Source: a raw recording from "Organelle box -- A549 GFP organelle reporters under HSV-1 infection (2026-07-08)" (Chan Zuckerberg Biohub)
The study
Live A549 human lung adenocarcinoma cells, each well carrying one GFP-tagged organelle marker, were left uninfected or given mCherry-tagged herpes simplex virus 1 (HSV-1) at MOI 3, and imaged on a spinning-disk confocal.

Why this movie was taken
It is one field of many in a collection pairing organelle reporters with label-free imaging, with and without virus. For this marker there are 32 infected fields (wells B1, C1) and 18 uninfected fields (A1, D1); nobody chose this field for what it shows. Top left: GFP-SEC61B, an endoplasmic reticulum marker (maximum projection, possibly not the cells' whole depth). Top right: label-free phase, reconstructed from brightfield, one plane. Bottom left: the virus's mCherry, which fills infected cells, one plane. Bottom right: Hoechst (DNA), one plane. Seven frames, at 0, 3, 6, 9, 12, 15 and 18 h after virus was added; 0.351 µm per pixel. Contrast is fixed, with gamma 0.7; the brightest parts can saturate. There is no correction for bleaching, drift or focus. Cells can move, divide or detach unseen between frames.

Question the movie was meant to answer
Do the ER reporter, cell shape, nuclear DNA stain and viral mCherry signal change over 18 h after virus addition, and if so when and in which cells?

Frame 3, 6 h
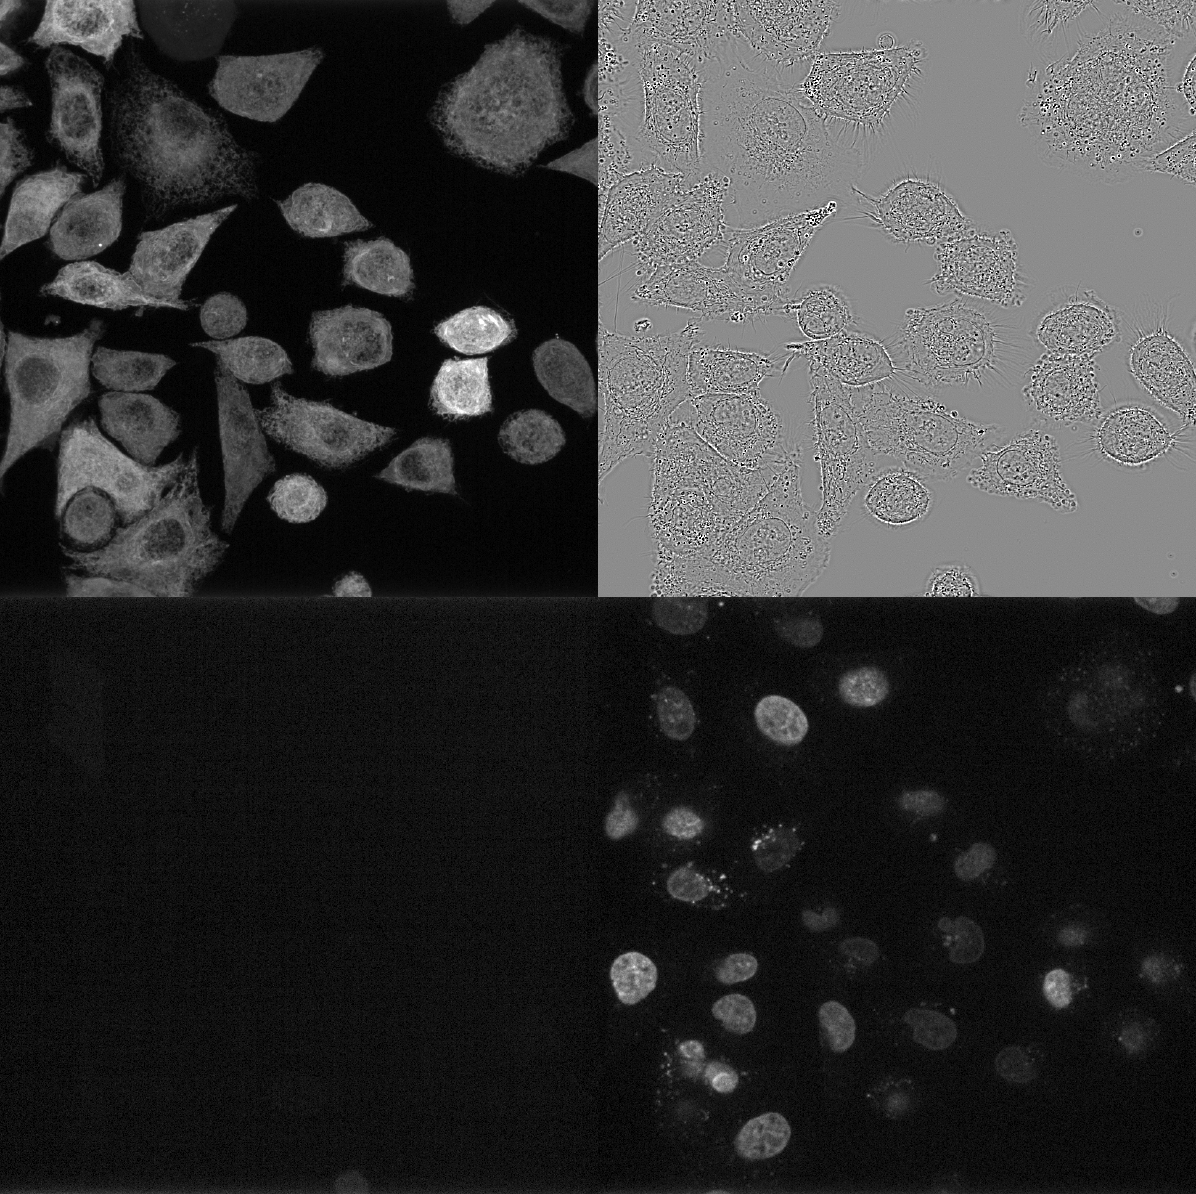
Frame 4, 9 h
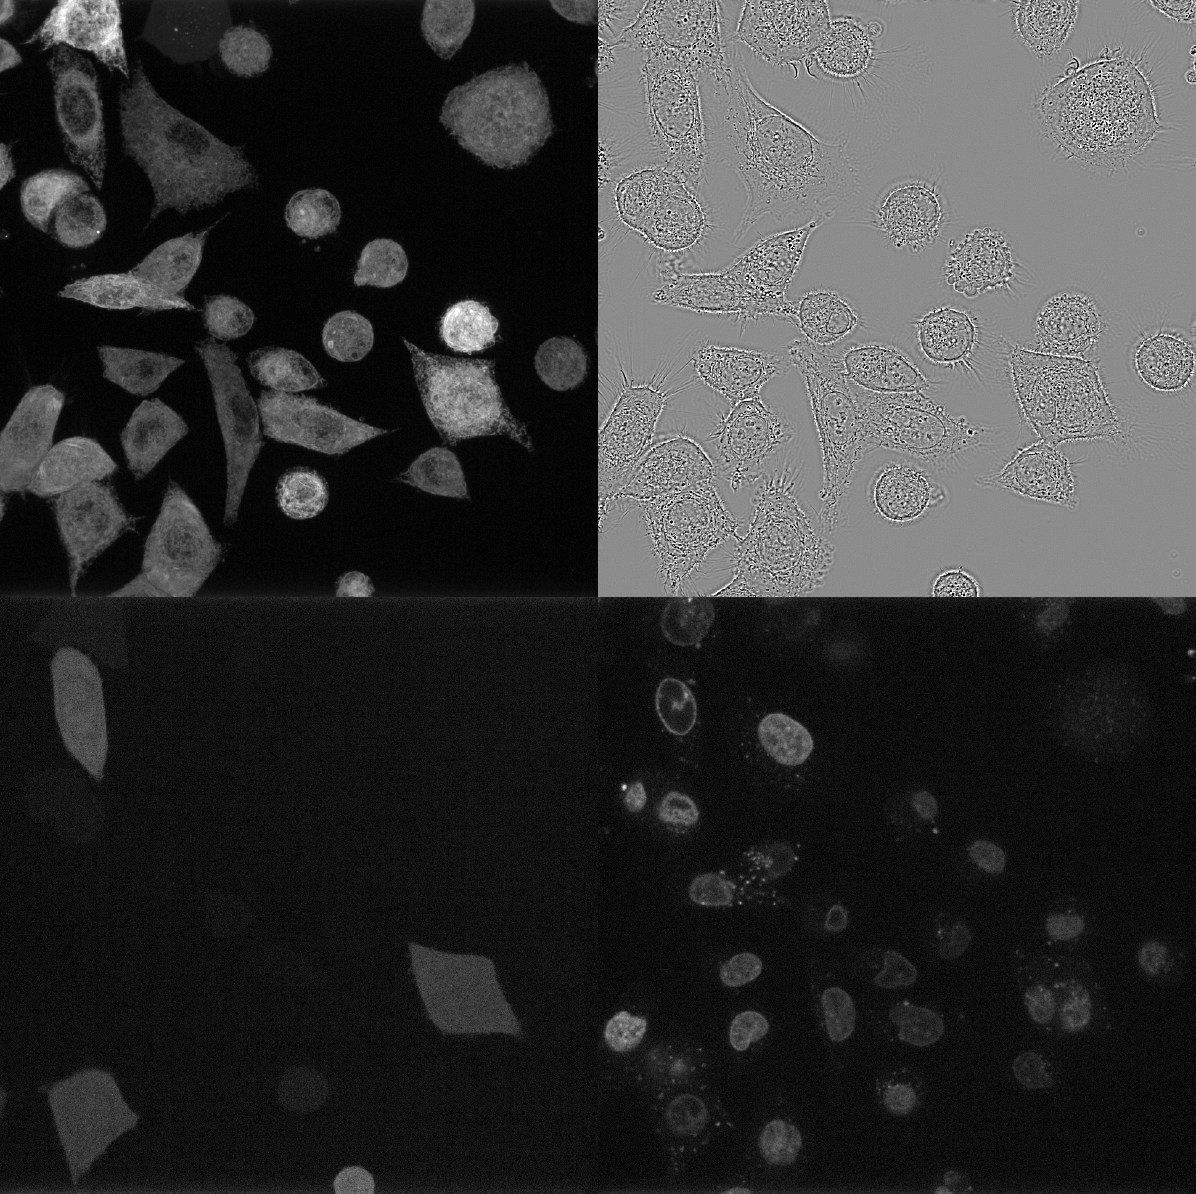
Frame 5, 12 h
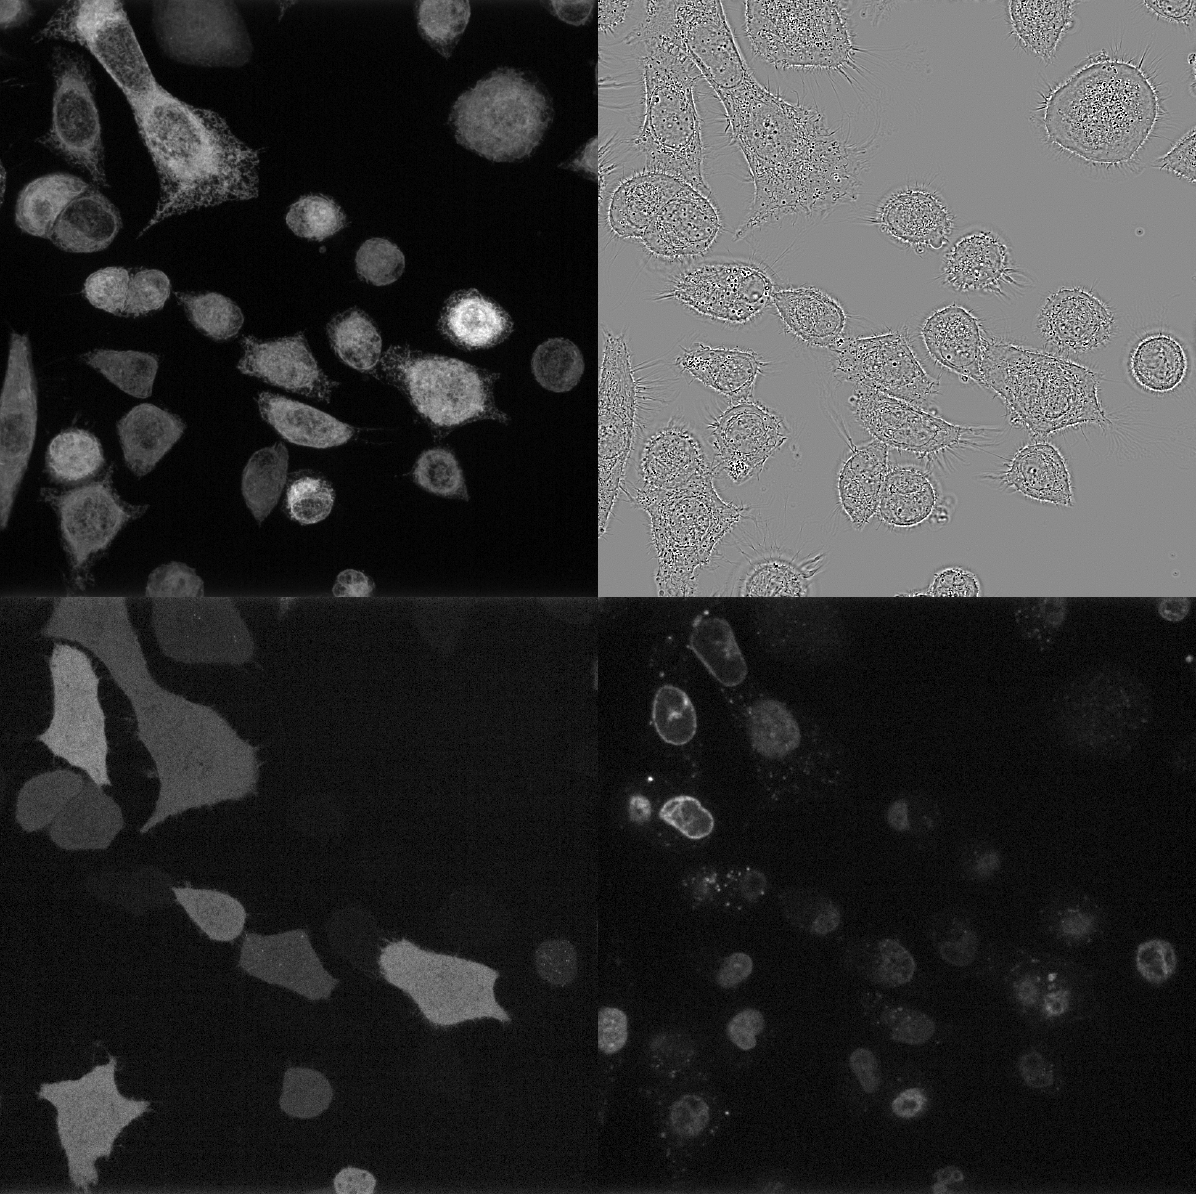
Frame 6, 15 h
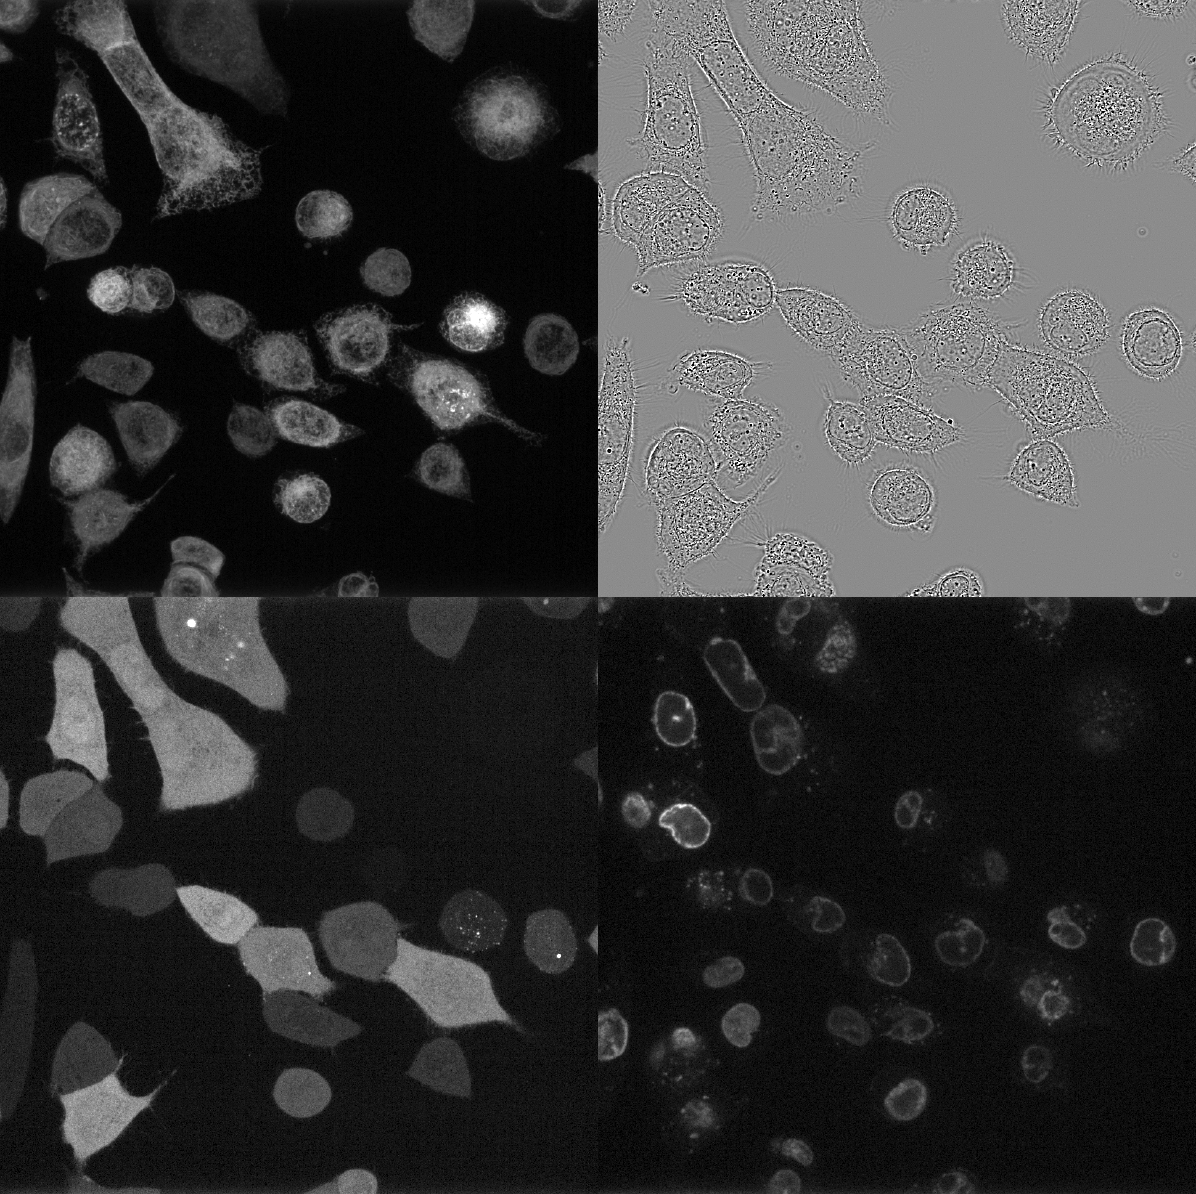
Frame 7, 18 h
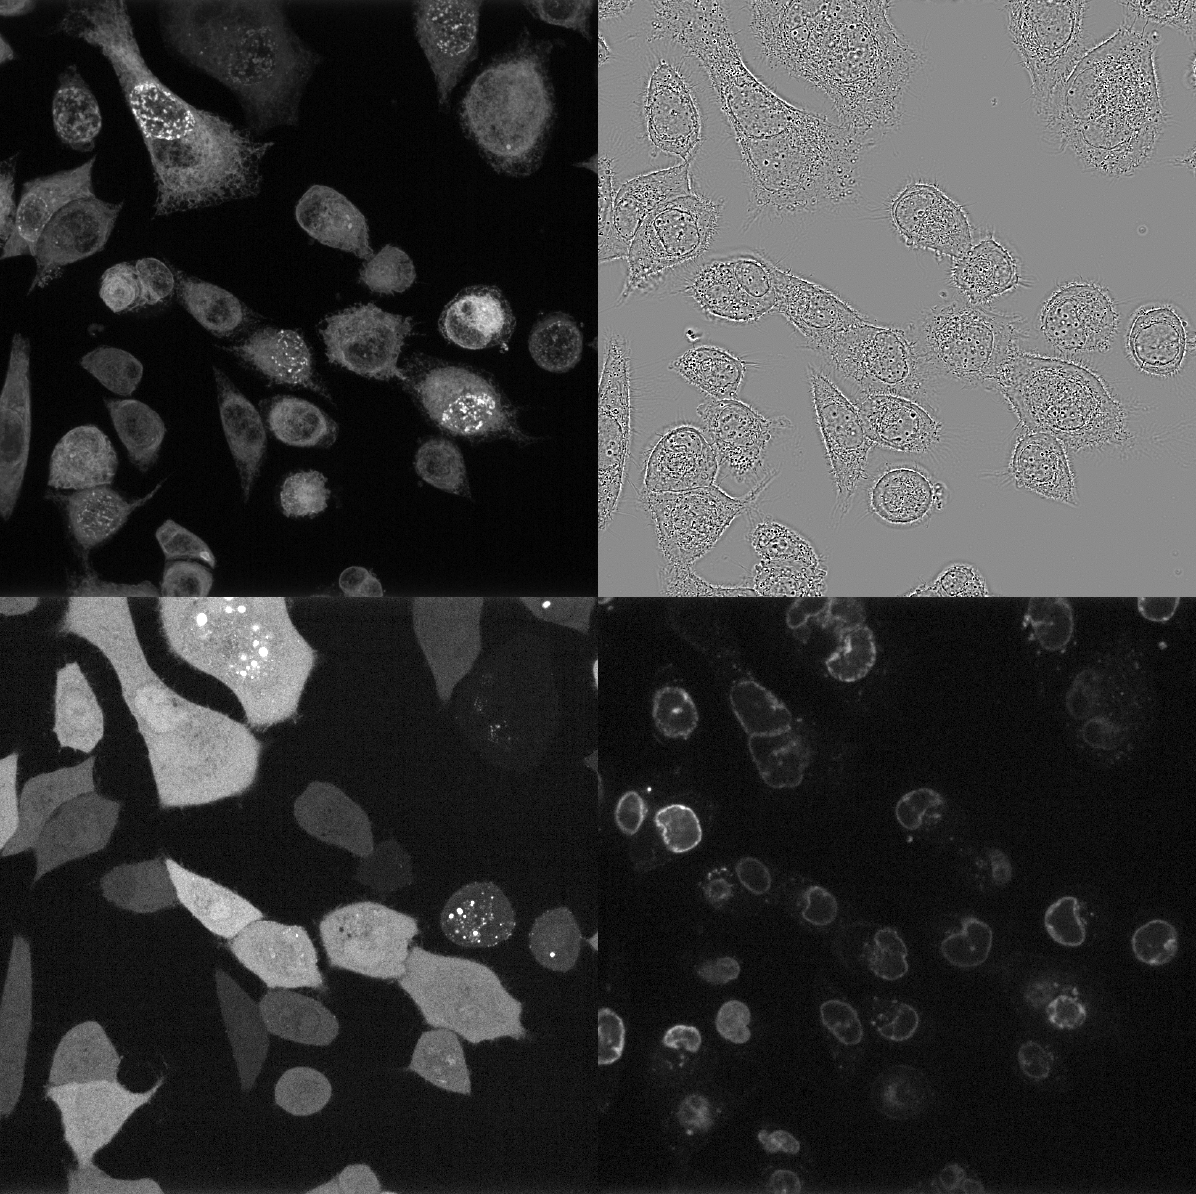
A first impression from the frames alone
SEC61B spots gather over only one of two nuclei in an apparently shared cytoplasm. Frames: dense SEC61B spots appear over one of the diamond cell's two nuclei at 15 h and intensify by 18 h. At 18 h the fused upper-left cell has the same one-nucleus pattern. Known: the ER is continuous with the nuclear envelope, and HSV-1 capsids leave the nucleus through it. Inference: if the cytoplasm is shared, cytoplasmic viral proteins and reporter should reach both nuclei, so the difference points to a nucleus-autonomous trigger such as the local stage of replication or capsid egress. The spots could be folded inner nuclear membrane, stacked ER or reporter aggregates. A projection cannot separate nuclear surface from interior.

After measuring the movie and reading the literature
Infected fused cells: ER spots favour one nucleus
In three herpes-infected cells with two nuclei inside one apparently shared body, bright spots of an endoplasmic reticulum protein built up over one nucleus while the other lacked them, and in one of the three the second nucleus caught up hours later.

The tests that would settle cause are missing: photobleaching between halves, a viral stage marker per nucleus, and depth. What follows is timing seen in a few cells.

HSV-1 infection can fuse neighbours, leaving several nuclei in one body. The first reader saw spots of the ER reporter SEC61B over one nucleus of two in the diamond cell and the upper-left cell. Both are real. With one common normaliser, the spotted nucleus carries 1.66 times the spot signal of its partner at 15 h and 3.31 times at 18 h in the diamond, and 3.23 times at 18 h in the upper-left cell, where no difference in its favour existed before. Spotted nuclei are absent from 77 uninfected nuclei at 18 h and make up about one in six infected ones, some automatic hits being false.

Another field shows the sequence whole. In B_1_1 two nuclei in a body already uniform in mCherry at 6 h differ fourfold at 12 h and are alike by 18 h. So the imbalance can be a delay. In C_1_2 a fused cell is unequal, 1.70, without being one-sided. Of 15 multinucleate cells inspected, 3 were clearly one-sided, 1 unequal, 2 spotted over both nuclei, 1 weakly meshed, 7 unspotted and 1 unclear.

Does infection age decide? In the two cells where mCherry reveals the earlier body, upper-left and C_1_2, its nucleus spotted first or more. That is two of two, weak evidence. The upper-left nucleus was also ahead in chromatin margination at 12 h, yet its partner was marginated by 15 h and still unspotted at 18 h, so margination is not enough. Cells with two nuclei from the start spotted over both in the same frame, which fits; one of these was mildly unequal too, 1.35, which does not help. In the diamond and B_1_1 the order is unknown.

The first reader's premise of fully pooled contents is only half shown. mCherry is level beside the upper-left junction at 15 h (0.313/0.309), but GFP is not (0.27/0.13), so ER mixing may be incomplete. A per-nucleus infection timetable is the best reading at about even odds; intrinsic nuclear differences and incomplete ER mixing remain.

A maximum projection is unlikely to create a difference that stops at one nuclear outline, but it cannot say whether spots lie inside, on or above the nucleus. The archive's stacks could.

No paper accompanies the record. The nearest print opened is VAPA puncta in KSHV-infected nuclei (PMC12548478). Ten searches of open titles and abstracts found no comparison of nuclei within one fused infected cell; that is not proof of absence.

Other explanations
1. Intrinsic nuclear differences (size, lamina, ploidy, genome number) rather than infection age, ~25%. For: order unknown in two clear cells; one original binucleate is unequal; many syncytia never spot. Against: 2 of 2 ordered cells; B_1_1 catches up.
2. Incomplete ER mixing or local gradients, ~15%. For: GFP differs at the upper-left junction and between cytoplasm patches in B_1_1 (0.161/0.026 at 12 h) and the diamond (0.357/0.071 at 15 h), though thickness also changes these. Against: mCherry is near level, but it is soluble and does not prove ER exchange.
3. Overlapping or abutting separate cells, ~4%. Against: one phase outline, no clear mCherry step, mCherry equalises after contact.
4. Projection, focus or scaling, ~6%. The maximum projection could place ER above or below onto a nucleus, and the diamond's second nucleus is blurred in the single Hoechst plane. Against: spots end at one nuclear outline in the upper-left cell, whose two nuclei are both sharp; 0/77 uninfected. Projection cannot easily make the difference, but it does prevent placing spots in, on or above the nucleus.
5. Chromatin margination alone: not sufficient, since the unspotted upper-left nucleus is marginated at 15 and 18 h.

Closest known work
Nearest opened: PMC12548478 (passages). KSHV lytic cells expand nucleoplasmic reticulum, and the ER protein VAPA forms bright puncta and tubules through the nucleus late. Same: late punctate ER protein at herpesvirus-infected nuclei. Differs: KSHV, fixed cells, VAPA, no comparison of nuclei in fused cells in the passages read. Left as new: timing that differs between nuclei of one fused HSV-1 cell, watched live.
PMC6406291 (passages): HSV-1 raises VAPB at the nuclear envelope (NE:ER 1.18 to 1.80 at 16 h); rim signal, nothing on fused cells in the passages read.
PMC9262197 (passages): nuclear-envelope bulges and perinuclear particles in HSV-1 cells; no SEC61B or fused cells in the passages read.
PMC6080407 (passages): herpesvirus ER-to-Golgi membranes by electron microscopy; no match in the passages read.
PMC8673650 (not opened; abstract): chromatin marginalisation in HSV-1 infection.
PMC10535440, PMC10675736 (not opened; abstracts): HSV-1 syncytia, abstracts silent on timing between nuclei.

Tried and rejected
Relative spot index per nucleus: misleading in dim nuclei. It gave 1.16 for the upper-left nucleus at 12 h without bright spots, 0.77 vs 0.81 for C_1_2 at 15 h, and a reversed 1.02 vs 1.45 for B_1_1 at 18 h; replaced by a common normaliser.
Automatic positives: several false on inspection, so 20/119 is approximate.
Earlier description of a C_1_2 multinucleate cell as spotted throughout: on inspection a weak mesh.
Earlier statement that GFP is nearly level in the upper-left cell: true of distant patches at 15 h, not beside the junction.
Order by mCherry in the diamond and B_1_1: both bodies dark before fusion, or equal at first signal.
High mCherry as the cause: high-mCherry B_1_7 syncytia lack spots.
Not counted: B_1_1 near (305,229), lobes not separable.

